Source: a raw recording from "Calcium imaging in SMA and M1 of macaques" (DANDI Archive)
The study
The authors used head-mounted one-photon miniscopes and implanted gradient-index lenses to image GCaMP6f in deep-layer projection neurons of the supplementary motor area (SMA) or primary motor cortex (M1) in four rhesus macaques, at rest or during arm reaching. The collection was made to compare activity between conditions and to examine synchrony and sequential activation.

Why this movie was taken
It is one of the rest recordings (no task, no stimulus) from the SMA of awake female macaque F, 5 years old. GCaMP6f, mainly in projection neurons, brightens as calcium rises with firing. Left: raw fluorescence, mostly out-of-focus glow. Right: same field as dF/F, diffuse background removed by spatial band-pass, above each pixel's 25th percentile in this clip, fixed asinh scale from 0 (black) to +1.7% (white). Fine speckle is noise; tissue movement can also outline vessels or steady spots. The clip runs 0 to 29.8 s, 150 frames, 0.2 s apart (10 Hz, two raw frames averaged), pixels binned 4x4. It is a short excerpt placed around one randomly chosen entry in the authors' event table; the cell and time are not given. No motion or bleaching correction; scale not recorded; orientation may be rotated or mirrored.

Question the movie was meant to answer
Do individual SMA neurons show calcium changes at rest, and if so where, when and with what timing relative to each other?

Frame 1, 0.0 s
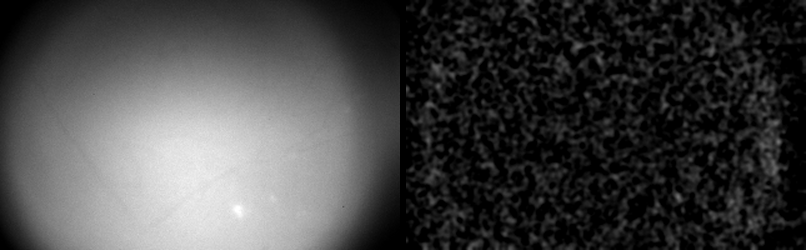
The supplementary motor area sits in medial frontal cortex and helps plan and sequence movement. Its deep-layer projection neurons send axons to other motor areas and the striatum, and its large layer V cells reach the brainstem and spinal cord (PMC7893167). When such a neuron spikes, voltage-gated channels admit calcium, GCaMP6f binds it and brightens, and buffering and extrusion then bring calcium down. In other preparations a short burst gives a rise within a few tenths of a second and a decay over about a second or less, so 0.2 s sampling can order cells only coarsely and will not resolve spikes. With no task here, any firing must come from ongoing recurrent and thalamic input or from unmonitored small movements.

At this moment one neuron may already hold raised calcium. The faint body beside the compact bright one carries a weak, soma-sized dF/F spot, about 0.7% above its baseline, though one frame cannot say whether it is rising or falling. The bright body itself has no matching dF/F signal, so it is probably a strongly labelled cell or cluster at its usual level. Thin dark lines crossing the glow are probably blood vessels absorbing light. The weak, broad elevation along one lens margin is too diffuse for one cell; neuropil, movement or edge effects could explain it.

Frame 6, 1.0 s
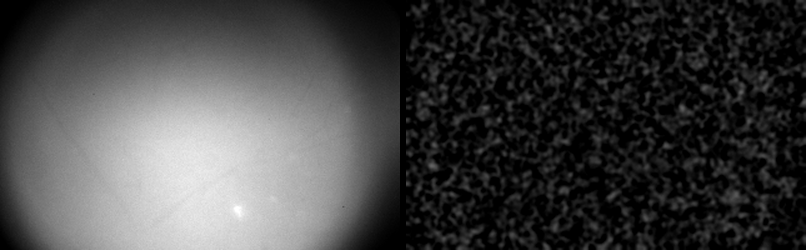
The faint body beside the brightest one is probably a neuron finishing a small calcium transient. Its soma-sized signal holds at about 0.7 to 0.8% from 0.0 to 0.4 s, most distinct at 0.2 s, then drops to about 0.3% by 0.6 s and stays near there through 1.0 s, hard to see in the speckle. The raw spot dims in step.

A main fall within about 0.2 s, followed by a low remainder, fits calcium being cleared and GCaMP6f releasing it after a few spikes. The onset is unclear and probably precedes the clip. Slight tissue movement could also modulate a steady spot, but the much brighter body next to it shows no matching change, which favours activity in that one cell. The signal is weak, so this stays tentative.

By 1.0 s a second cell may be starting to fire: a weak, diffuse rise of about 0.6% appears near the lens margin, beyond the faint neighbour. The broad elevation near the margins fades gradually without resolving into cells, so an optical or movement source is more likely than coordinated firing.

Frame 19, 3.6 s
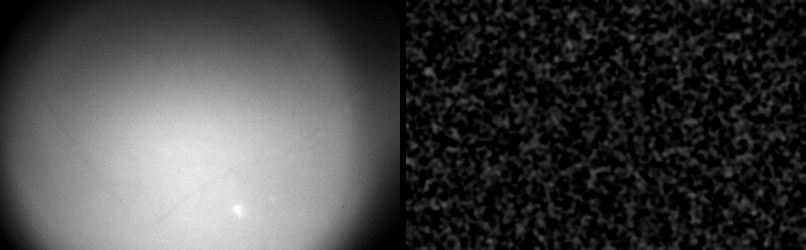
A neuron near the lens margin, beyond the faint neighbour, probably fires in two episodes. Its soma-sized dF/F builds from about 0.6% at 1.0 s to a peak near 1.0% at 1.6 s, halves by 1.8 s and is back at baseline by 2.6 s; a smaller rise to about 0.6% follows at the same place at 3.2 s. Stepwise growth over several samples fits calcium accumulating across a few spikes, and a return at one fixed place suits a soma better than a shifting edge. I will call it the outer neuron.

A second cell, in the central tissue, probably fires at 2.8 s. It jumps to about 1.7% within one sample, then falls to 0.9% at 3.0 s and 0.5% at 3.2 s. The spot is about as wide as the outer neuron's and leaves this tail, so a few closely spaced spikes explain it better than a sensor fault.

The faint neighbour has dropped to its lowest level by 2.0 s and stays there to 3.6 s. Its raw dimming and the loss of its dF/F are the same event, since the dF/F view cannot show dips below baseline, so the dimming neither weakens nor independently supports the earlier transient. By 3.6 s no cell stands out.

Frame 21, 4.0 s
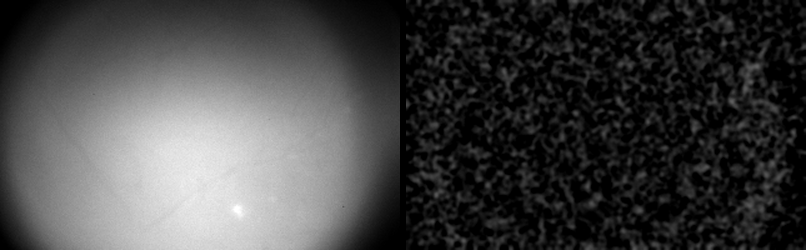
No SMA neuron fires convincingly over this interval; the main change is a brief, broad brightening that belongs to no single cell. At 4.0 s weak dF/F covers a long, patchy band along one margin of the glow, while a strip just outside it darkens. It is almost absent at 3.8 s, so it arises within one sample.

A small change in focus, tilt or illumination would do this, because the glow falls off steeply there, and brain pulsation, breathing or a head movement could supply it. The brightest body does not measurably move sideways at 4.0 s, so a simple slip beneath the lens is not shown. Synchronous input to neuropil could also raise calcium broadly, but it would not obviously follow the lens edge.

A few patches within and beside the band approach soma size, yet they appear together in one frame and none stands out. The outer neuron's earlier rises were compact and confined to one place, so this band does not explain them. The brightest body shows no dF/F transient.

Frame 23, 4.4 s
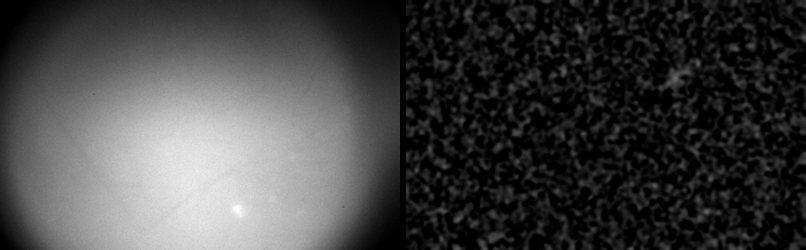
One deep SMA neuron may be firing weakly, well inside the lens margin and away from the bright body. A roughly soma-sized dF/F patch is absent at 4.0 s, about 0.5% at 4.2 s and about 0.6% at 4.4 s. A rise held at one site over two successive samples fits calcium entering during a few spikes while GCaMP6f binds it. The patch is slightly elongated, with blurred edges and no clear raw body, so the source could be an out-of-focus soma with some dendrite. It lies close to a vessel, so a small vessel movement remains an alternative, although the brightest body does not visibly move.

The marginal band weakens at 4.2 s and has gone by 4.4 s, so it was brief, as a passing optical or mechanical disturbance would be. A dim body beyond the faint neighbour carries a weak arc of dF/F at 4.2 s, only 0.3 to 0.4% above baseline; a little calcium entry or noise would each explain it. The brightest body shows no calcium rise.

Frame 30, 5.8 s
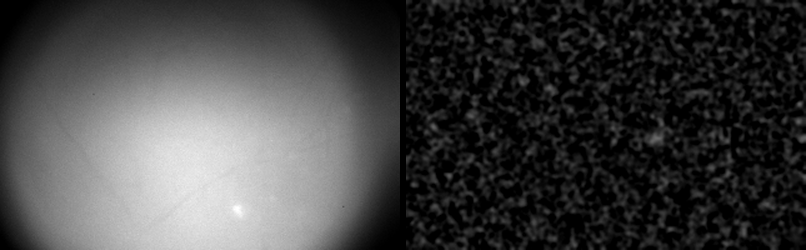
A neuron deeper inside the lens margin may be starting to fire at 5.8 s. A diffuse, roughly soma-sized dF/F patch of about 0.75% appears there with no clear precursor at 5.6 s, as calcium entry during a few spikes in one out-of-focus cell would produce. The brightest body has not measurably moved and the vessels keep their usual contrast, so a tissue shift or focus change is not indicated. A thin dark line in the same frame is straight and follows no vessel, so it is more likely sensor readout than tissue. The patch still rests on one frame.

The patch of 4.2 to 4.4 s falls to about 0.2% at 4.6 s and does not clearly recover. That loss is quick but possible for GCaMP6f after a very small calcium entry, and any remaining tail would be hidden in the noise, so the earlier reading stays tentative. The brightest body stays at its usual level.

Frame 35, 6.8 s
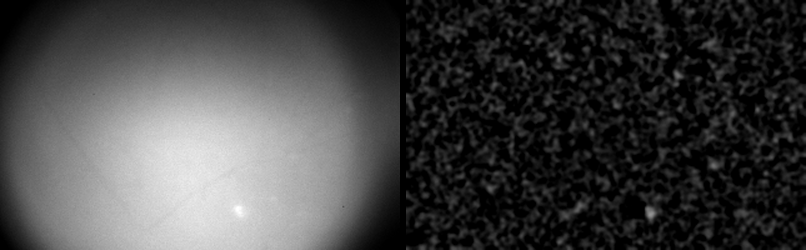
By 6.8 s the tissue has probably slipped sideways under the lens, rather than the brightest cell having fired. Its dF/F pairs a compact bright spot on one flank with a dark patch on the other, and the raw body sits about a tenth of its width toward the bright side. A calcium rise would brighten the soma without darkening its neighbour; displacement of a steady, strongly labelled cell produces exactly this pair. Breathing, pulsation or a small head movement could cause it.

The patch that appeared at 5.8 s persists at the same site at 6.0 s, weaker and broader, and is lost by 6.2 to 6.4 s. That short decay modestly strengthens the case for a few spikes in one out-of-focus neuron.

Just before the slip, the site that rose at 4.2 to 4.4 s brightens again: about 0.4% at 6.4 s, 0.7% at 6.6 s and 0.3% at 6.8 s. Recurrence at one place, peaking before the largest displacement, favours a weakly firing neuron there, although a nearby vessel keeps this tentative. A weaker rise of 0.3 to 0.4% accompanies it at 6.4 to 6.6 s in the dimmer tissue opposite the brightest body. Two small rises in one sample cannot establish coordination.

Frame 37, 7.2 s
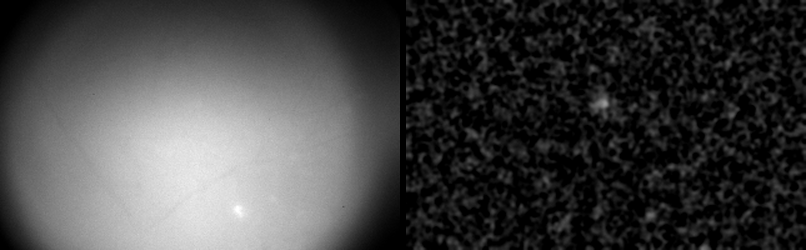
One SMA neuron in the central tissue, well away from the brightest body, is probably starting to fire. A soma-sized dF/F patch of about 1.0%, with a brighter core and a diffuse halo, appears there at 7.2 s, with no convincing precursor at 6.8 or 7.0 s. It lies a few cell widths from the central cell that brightened at 2.8 s, so it is a different neuron. A few spikes could open enough calcium channels to load GCaMP6f within one 0.2 s sample, and scattered light from a slightly out-of-focus soma would explain the halo.

The patch has no dark partner and appears while the tissue is moving back, so it fits displacement less well than the brightest body's signal did. It still rests on one frame without a clear raw counterpart; a decaying tail would strengthen it.

Meanwhile the tissue settles back: the brightest body's sideways offset shrinks from 6.8 through 7.2 s, the dark patch beside it is largely gone by 7.0 s, and the bright flank shrinks, then dims. The recurring patch near the vessel is back in the noise by 7.0 s, a short event of the kind a few spikes would give.

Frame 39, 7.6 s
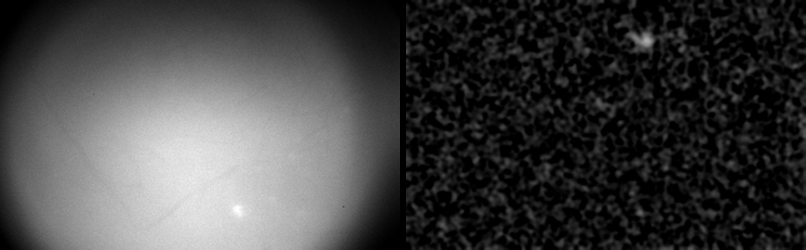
A second SMA neuron is probably firing now, in the dimmer tissue toward the lens margin opposite the brightest body. Its dF/F patch is indistinct at 7.2 s, clear at 7.4 s, and larger and brighter at 7.6 s. Growth over successive samples fits calcium entering over several spikes while GCaMP6f binds it. A short extension from the core could be a proximal dendrite or a neighbouring cell, but is barely above the speckle.

The central neuron's signal persists at 7.4 s, broader and less peaked, and is nearly gone by 7.6 s. That brief tail strengthens the case for a few spikes, since noise would rarely last two samples at one site.

The second cell appears about one sample after the first, but a single pairing cannot show that one drives the other. A vessel looks sharper by 7.6 s, so a focus change may contribute, although neither patch has a clear dark partner. The brightest body shows no calcium rise.

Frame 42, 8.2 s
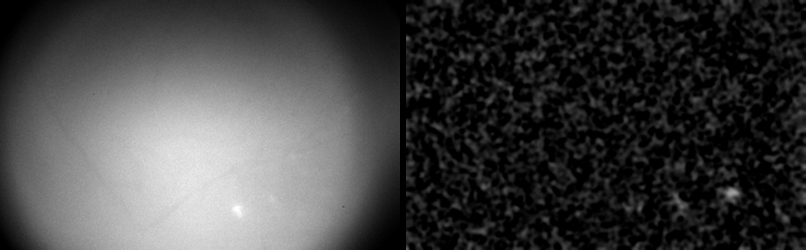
The outer neuron, near the lens margin beyond the faint neighbour of the brightest body, is probably firing again. Its compact, soma-sized dF/F jumps from baseline at 8.0 s to about 1.1% at 8.2 s, well above the speckle. Calcium entry during a few closely spaced spikes could raise GCaMP6f this much within one sample. The spot lies within a fraction of a soma width of the rises at 1.6 and 3.2 s, so this is very likely the same cell, and recurrence strengthens the earlier reading.

The second neuron's signal shrinks and dims at 7.8 s and is gone by 8.0 s. That rise over two samples followed by decay makes it one of the better candidate transients so far.

The faint neighbour also begins to brighten, from about 0.3% at 8.0 s to 0.6% at 8.2 s, as a weak, oblique dF/F patch. The brightest body is offset slightly in the same frame, so displacement could distort the patch, but renewed calcium entry is at least as likely. The outer neuron and the faint neighbour therefore rise in the same sample; one coincidence cannot show that they are coupled.

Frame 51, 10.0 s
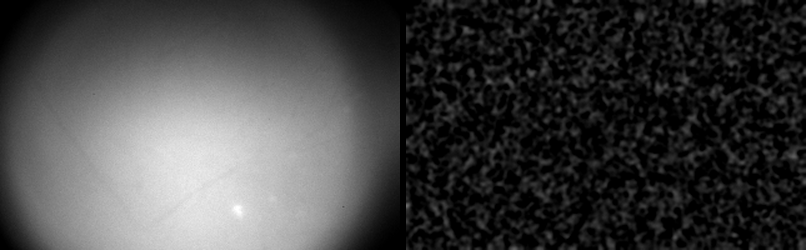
The outer neuron clears its calcium: its dF/F persists at the same site at 8.4 s, smaller and dimmer, is about 0.4% at 8.6 s and is lost by 8.8 s. A fast rise and stepwise loss over about half a second fit a few spikes followed by clearance, so this is among the clearer transients. Nothing shows what drove it.

The faint neighbour of the brightest body is probably active too, and for longer. It stays 0.3 to 0.6% above baseline from 8.2 to 9.0 s, becomes a compact spot exactly over the raw body at 9.2 s, holds about 0.7% to 9.4 s, then fades through 9.6 and 9.8 s to about 0.3% at 10.0 s. A second small burst on top of low-level activity would fit. The brightest body shows no paired bright and dark flanks that would signal a sideways slip, and vessel contrast does not rise with this signal, so focus is a weaker explanation.

The two cells begin to rise in the same sample, 8.2 s, but the outer neuron is silent again when the faint neighbour peaks about a second later. They may share an onset by chance; their later time courses differ.

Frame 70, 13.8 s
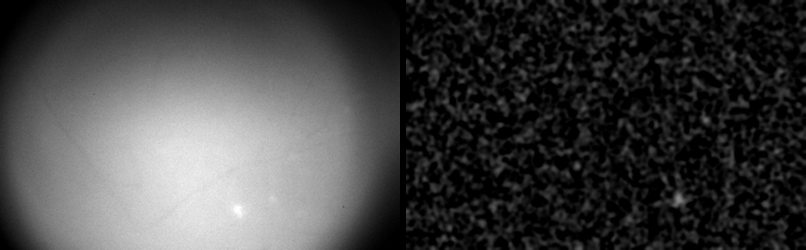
The faint neighbour of the brightest body is the likeliest active SMA neuron here, probably firing in separate small bursts. Its dF/F is near baseline at 10.6 and 10.8 s, builds from 11.0 s to about 1.0% at 11.8 s, stays high to 12.4 s and is weak by 12.6 s. It falls to about 0.3% at 13.4 s, then climbs again from 13.6 s to about 1.2% at 13.8 s, the strongest value so far. Repeated calcium entry followed by only partial clearance would explain this, and recurrence at the same soma strengthens my earlier tentative reading.

Focus is a poor explanation, because vessel contrast is at its lowest near 11.2 s, while this signal is rising, and is ordinary at 13.8 s. The brightest body shows no matching rise or paired flanks at those moments. It has only a weak signal at 10.6 s, gone by 11.2 s, which could be slight displacement.

A small, faint spot in the tissue toward the lens margin also appears at 13.8 s, but one frame near the noise cannot establish co-firing.

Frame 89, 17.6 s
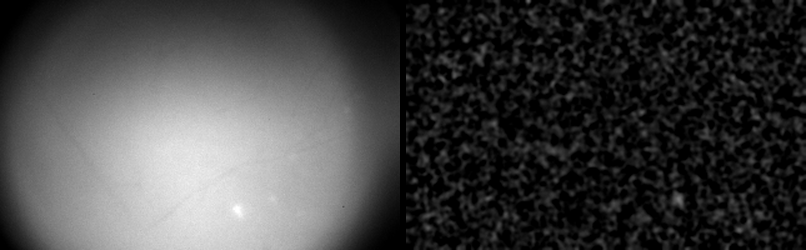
A neuron at the lens margin gives the clearest sustained calcium transient so far. Its dF/F is near baseline at 15.0 s, jumps to about 1.3% at 15.2 s and peaks at 1.4% at 15.4 s, then falls to about 0.7% by 16.4 s, partly recovers to 1.0% at 16.6 s and is faint by 17.2 to 17.6 s. The fast rise fits a burst loading GCaMP6f; the slow, uneven decline suggests further spikes during clearance. Its faint raw body remains visible at 17.6 s, so loss of focus does not explain the fading.

The outer neuron fires just before it, reaching about 0.9% at 15.0 s and 0.4% at 15.2 s at the same place as its earlier events. The faint neighbour of the brightest body dims after 13.8 s without settling fully, then rises sharply at 16.2 s and stays at 1.1 to 1.4% until 17.2 s, its strongest and longest activity yet, before weakening to about 0.9% at 17.6 s. The brightest body shifts slightly near 16.8 s, after this rise began.

A weak, brief rise in the far-side neuron, opposite the brightest body, accompanies it at 16.2 s. Several cells are thus active within about two seconds, but their onsets are staggered and one pass cannot establish a sequence. A single-frame central spot at 17.0 s remains unconvincing.

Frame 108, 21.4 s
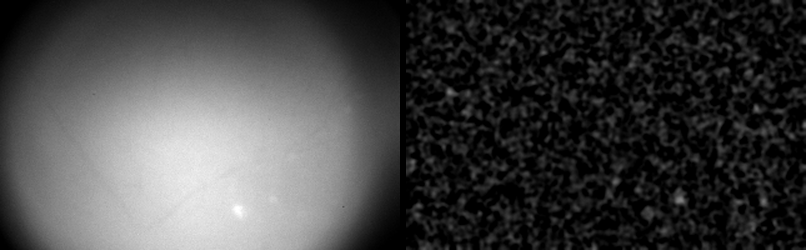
Three neighbouring SMA neurons probably take turns to fire here. The faint neighbour of the brightest body holds about 0.9% to 17.8 s, drops to 0.3 to 0.4% by 18.0 to 18.8 s and is near baseline from 19.0 to 20.8 s. It then rises again to about 1.1% at 21.4 s, as a compact spot over the same raw body. Clearance followed by renewed calcium entry would explain this. Slight displacement remains possible, but the brightest body shows no paired flanks.

The dim body beyond it fires as the neighbour fades: its dF/F appears at about 0.8% at 18.0 s, holds at 18.2 s, weakens through 18.4 and 18.6 s and is gone by 18.8 s. A weaker rise of 0.5 to 0.6% returns there at 20.2 to 20.4 s. A spot just beside it at 19.8 s lasts one sample and could be another cell or noise.

The outer neuron fires twice at its usual site, reaching about 0.7% at 19.4 s and 0.8% at 20.8 s, the second leaving a tail at 21.0 s. The cells lie close together yet peak at different times, which argues against a shared movement and against population-wide synchrony.

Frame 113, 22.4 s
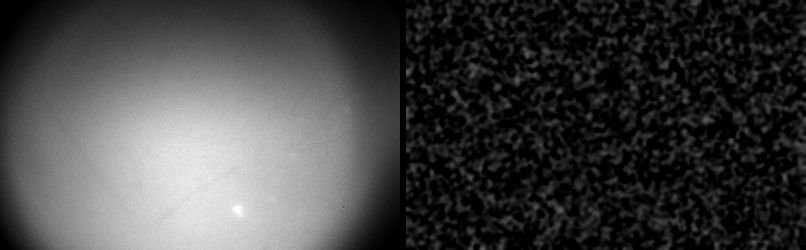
The faint neighbour of the brightest body is probably clearing calcium after its latest small burst, and the imaged neurons then fall quiet. Its dF/F spot is clear at 21.4 s, about 1.1%, smaller and dimmer at 21.6 s, about 0.5% at 21.8 s and lost in the speckle from 22.0 s. Halving within about 0.4 s at one soma fits calcium extrusion and GCaMP6f unbinding after a few spikes.

Focus explains it less well, because vessel contrast stays at its usual level through the decay. Slight displacement is not excluded at 21.4 s, but the signal continues to fall while the brightest body stays steady, without paired flanks.

A weaker spot nearer the lens margin at 21.4 s has no tail at 21.6 s, so it is not a convincing partner. By 22.4 s no cell stands out, although activity too weak to exceed the noise could continue.

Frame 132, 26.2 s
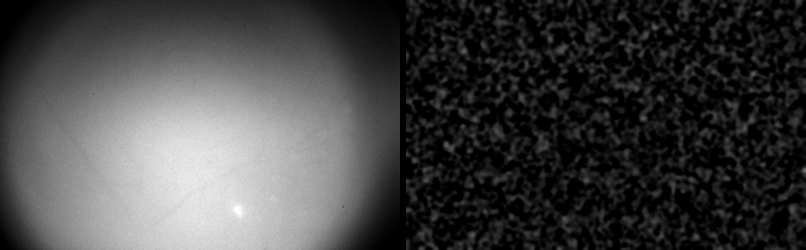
The outer neuron fires twice while the faint neighbour of the brightest body stays silent. The outer cell's dF/F rises to about 0.6% at 23.4 s and fades through 24.0 s, then jumps to about 1.0% at 25.2 s, leaves 0.6% at 25.4 s and is gone by 25.6 s. Both events sit at its usual site, and the rapid rise with a short tail fits a few spikes followed by calcium clearance. The dim body beyond the faint neighbour also brightens briefly, to about 0.8% at 23.2 s, and is mostly lost by 23.4 s; it peaks about one sample before the outer neuron, too close and too rarely to call a sequence.

The faint neighbour shows no renewed dF/F from 22.4 to 26.2 s and sits at its lowest level, so its bursts are separated by pauses of several seconds. Its silence while cells nearby fire argues that they do not simply share a movement or focus change.

At 25.6 s a short, narrow dF/F streak lies along the vessel, which loses much of its contrast in that frame alone. A slight vessel shift, or briefly less light absorbed by blood, is likelier than firing. A diffuse patch at 25.0 s beside the brightest body coincides with a small offset of that body, so displacement may explain it.

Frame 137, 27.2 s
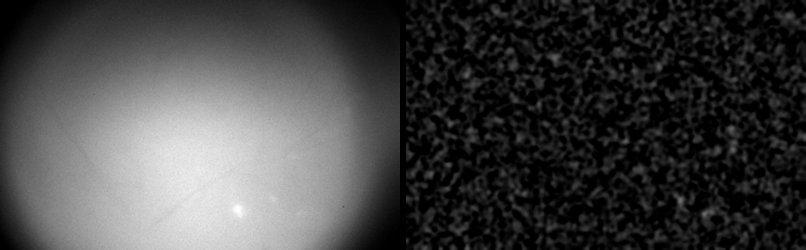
The dim body beyond the faint neighbour probably fires, shortly after a small tissue shift. Its dF/F is absent at 26.8 s, jumps to about 1.0% at 27.0 s and is about 0.7% at 27.2 s, as brief calcium entry and early clearance would produce. The site matches its rises at 18.0, 20.4 and 23.2 s. The brightest body is back in its usual position by 27.0 s, so displacement explains this poorly; the vessels are slightly clearer then, so a small focus contribution is possible, and the peak is flattened with dark borders.

The shift itself comes earlier. At 26.4 s the brightest body has a narrow dF/F spot along one flank and sits slightly to that side; the spot is only a diffuse trace at 26.6 s and gone by 26.8 s. A burst in that cell should light the whole soma, so displacement is likelier.

The faint neighbour climbs from its quiet level, with a weak spot at 26.6 s, a dip at 26.8 s and about 0.5 to 0.6% at 27.0 to 27.2 s. It is probably resuming small bursts. It overlaps the dim body's transient, but one overlap does not show that the two are driven together.

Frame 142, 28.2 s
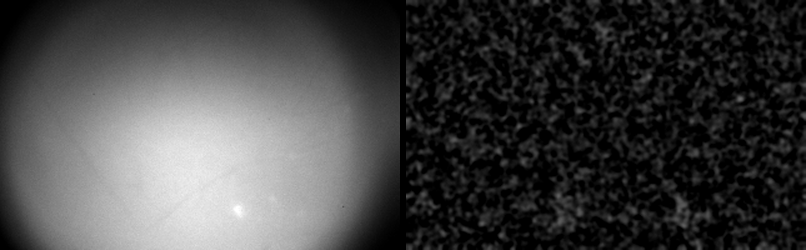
The central neuron that fired at 2.8 s fires again, well away from the brightest body. Its dF/F rises to about 0.6% at 27.4 s, becomes a strong, compact spot of about 1.3% at 27.6 s, falls to about 0.6% at 27.8 s and is lost by 28.0 s. Rise, peak and decay over three samples fit calcium entry and clearance, and the return to the same soma-sized site after 25 s of quiet makes noise or a sensor event unlikely. Halving in 0.2 s is fast, but a small calcium load cleared quickly could do it.

The faint neighbour of the brightest body probably continues a small burst: its dF/F is compact at 27.4 s, about 0.9%, weaker at 27.6 s and about 0.3% at 27.8 s, then 0.6% again at 28.0 to 28.2 s. The dim body beyond it fades by 27.6 s and shows a weaker rise of about 0.5% from 28.0 s.

At 28.2 s, diffuse patches appear together around that neighbour and, across the brightest body, beside the vessel. The brightest body has not moved, so sideways slip is unlikely; neuropil or out-of-focus cells could explain their breadth, and one shared frame does not establish co-firing.

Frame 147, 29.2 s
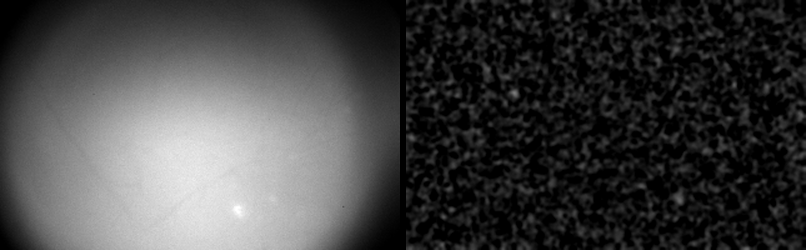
The faint neighbour of the brightest body probably keeps firing a few spikes at a time, close to the detection limit. Its signal is weaker at 28.4 s and about 0.3% at 28.6 s, returns as a compact spot over the raw body at 28.8 s, about 0.7%, and holds 0.6 to 0.7% at 29.0 and 29.2 s, although the spot itself looks faint at 29.0 s. A rise held over three samples at one soma suits small calcium entries better than single-frame noise, and the brightest body does not move meanwhile.

The diffuse patch beside the vessel fades separately, remaining clear at 28.4 s, weaker at 28.6 s and nearly gone by 28.8 s, whereas the diffuse glow around the faint neighbour has mostly gone by 28.4 s. This loosens the pairing I noted at 28.2 s and would fit an out-of-focus neuron or local neuropil clearing calcium. Vessel contrast hardly changes, so returning focus is not needed to explain it.

A small spot in the tissue on the far side of the vessels at 29.2 s has no precursor and cannot yet count as firing.

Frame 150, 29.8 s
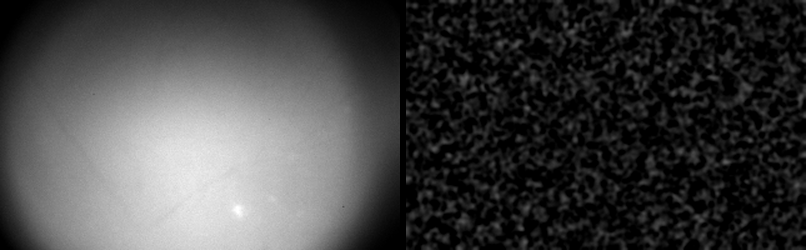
The imaged SMA neurons end the clip with no convincing new calcium transient. The faint neighbour's dF/F spot at 29.2 s leaves only a diffuse trace at 29.4 s, beside a dark patch, and is lost in the speckle by 29.6 s, though its level stays about 0.4% above its quietest stretches. Partial calcium clearance after a few spikes would fit; the brightest body has not moved, so a slip is not indicated. The small spot on the far side of the vessels is gone by 29.4 s, so it was probably noise.

A thin, straight streak appears only at 29.6 s; its line-like shape suits sensor readout better than a soma or dendrite. The weak arc around a dark patch toward the lens margin at 29.8 s more likely reflects movement or noise than firing.

Across the clip, several neurons probably show sparse, staggered calcium rises at rest. The best supported are the margin neuron from 15.2 s, the outer neuron that recurs at one site, the central neuron at 2.8 and 27.6 s, the dim body late in the clip, and the recurrent faint neighbour. Nothing establishes synchrony or a repeated sequence.

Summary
Deep-layer SMA projection neurons admit calcium when they spike, GCaMP6f brightens as it binds it, and clearance returns the signal to baseline. At rest, ongoing recurrent and thalamic input, or small unmonitored movements, could drive such spikes. Most of the imaged tissue stayed near baseline, but several cells gave small, probable transients of about 0.6 to 1.7%. The outer neuron, near the lens margin beyond the faint neighbour, rose repeatedly at one fixed site (peaks at 1.6, 3.2, 8.2, 15.0, 19.4, 20.8, 23.4 and 25.2 s). A central neuron fired at 2.8 s and again at 27.6 s, and another central cell at 7.2 to 7.4 s. A neuron in the dimmer tissue opposite the brightest body peaked at 7.6 s. The margin neuron jumped at 15.2 s, peaked at 15.4 s and faded until about 17.2 s. The faint neighbour of the brightest body was raised, with superimposed bursts, from about 8 to 18 s (strongest at 16.2 to 17.2 s), again at 21.4 s and from 26.6 s, and was quiet from about 2 to 8 s and 22.6 to 26.4 s. The dim body beyond it rose at 18.0, 20.4, 23.2 and 27.0 s. The brightest body never showed a convincing transient. Tissue displacement produced its paired bright and dark flanks at 6.8 s; an optical or mechanical disturbance probably produced the marginal band at 4.0 s.

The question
Largely yes: individual SMA neurons probably do show calcium changes at rest. The best evidence is the margin neuron (15.2 to 17.2 s), the outer neuron's and central neuron's return to fixed, soma-sized sites, and rises followed by decays over a few tenths of a second. Sideways shifts as large as those measured would change these sites by only about 0.15%, and vessel contrast did not follow them, so movement and focus explain most events poorly; the faint neighbour is less certain because its trace follows them weakly. Peaks were mostly staggered. The outer neuron preceded the margin neuron by about 0.2 s at 15.0 s, and the margin neuron and faint neighbour overlapped at 16.2 to 17.2 s. No pair of cells clearly fired together more than chance alignment would give, and I saw no repeated sequence, but so few events cannot exclude either. Signals close to the noise and 0.2 s sampling limit detection: even in mouse two-photon population imaging most one- and two-spike events go undetected (PMC8060029). I cannot say which event was in the authors' table.

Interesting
1. The outer neuron, dim body and faint neighbour lie close together yet followed different time courses; the outer neuron fired twice at 23 to 26 s while the faint neighbour was silent. They could receive separate inputs or differ in excitability. Fairly confident that they act separately, unsure why. Longer, motion-corrected recordings with limb and face tracking could test whether each cell follows different small movements.

2. The brightest body stayed nearly constant. It could be a silent, high-expressing neuron, an unhealthy cell with chronically raised calcium, a cluster, or autofluorescent material. Its core saturates the raw display, but the dF/F view also shows no clear transient. I am confident of that, not of its identity. Recording it during reaching, imaging at a calcium-insensitive excitation wavelength, and later histology would separate these.

3. The margin neuron's signal lasted about two seconds, with a rebound at 16.6 s and a slight elevation for several seconds more, whereas most other events vanished within about half a second. Brief transients in another rest recording from this animal also roughly halve within 0.2 to 0.4 s, so a longer or repeated spike train is the likeliest reason; slower clearance or high indicator level in that cell are alternatives. Moderate confidence. Full-rate traces, ideally alongside electrical recording, would test it.

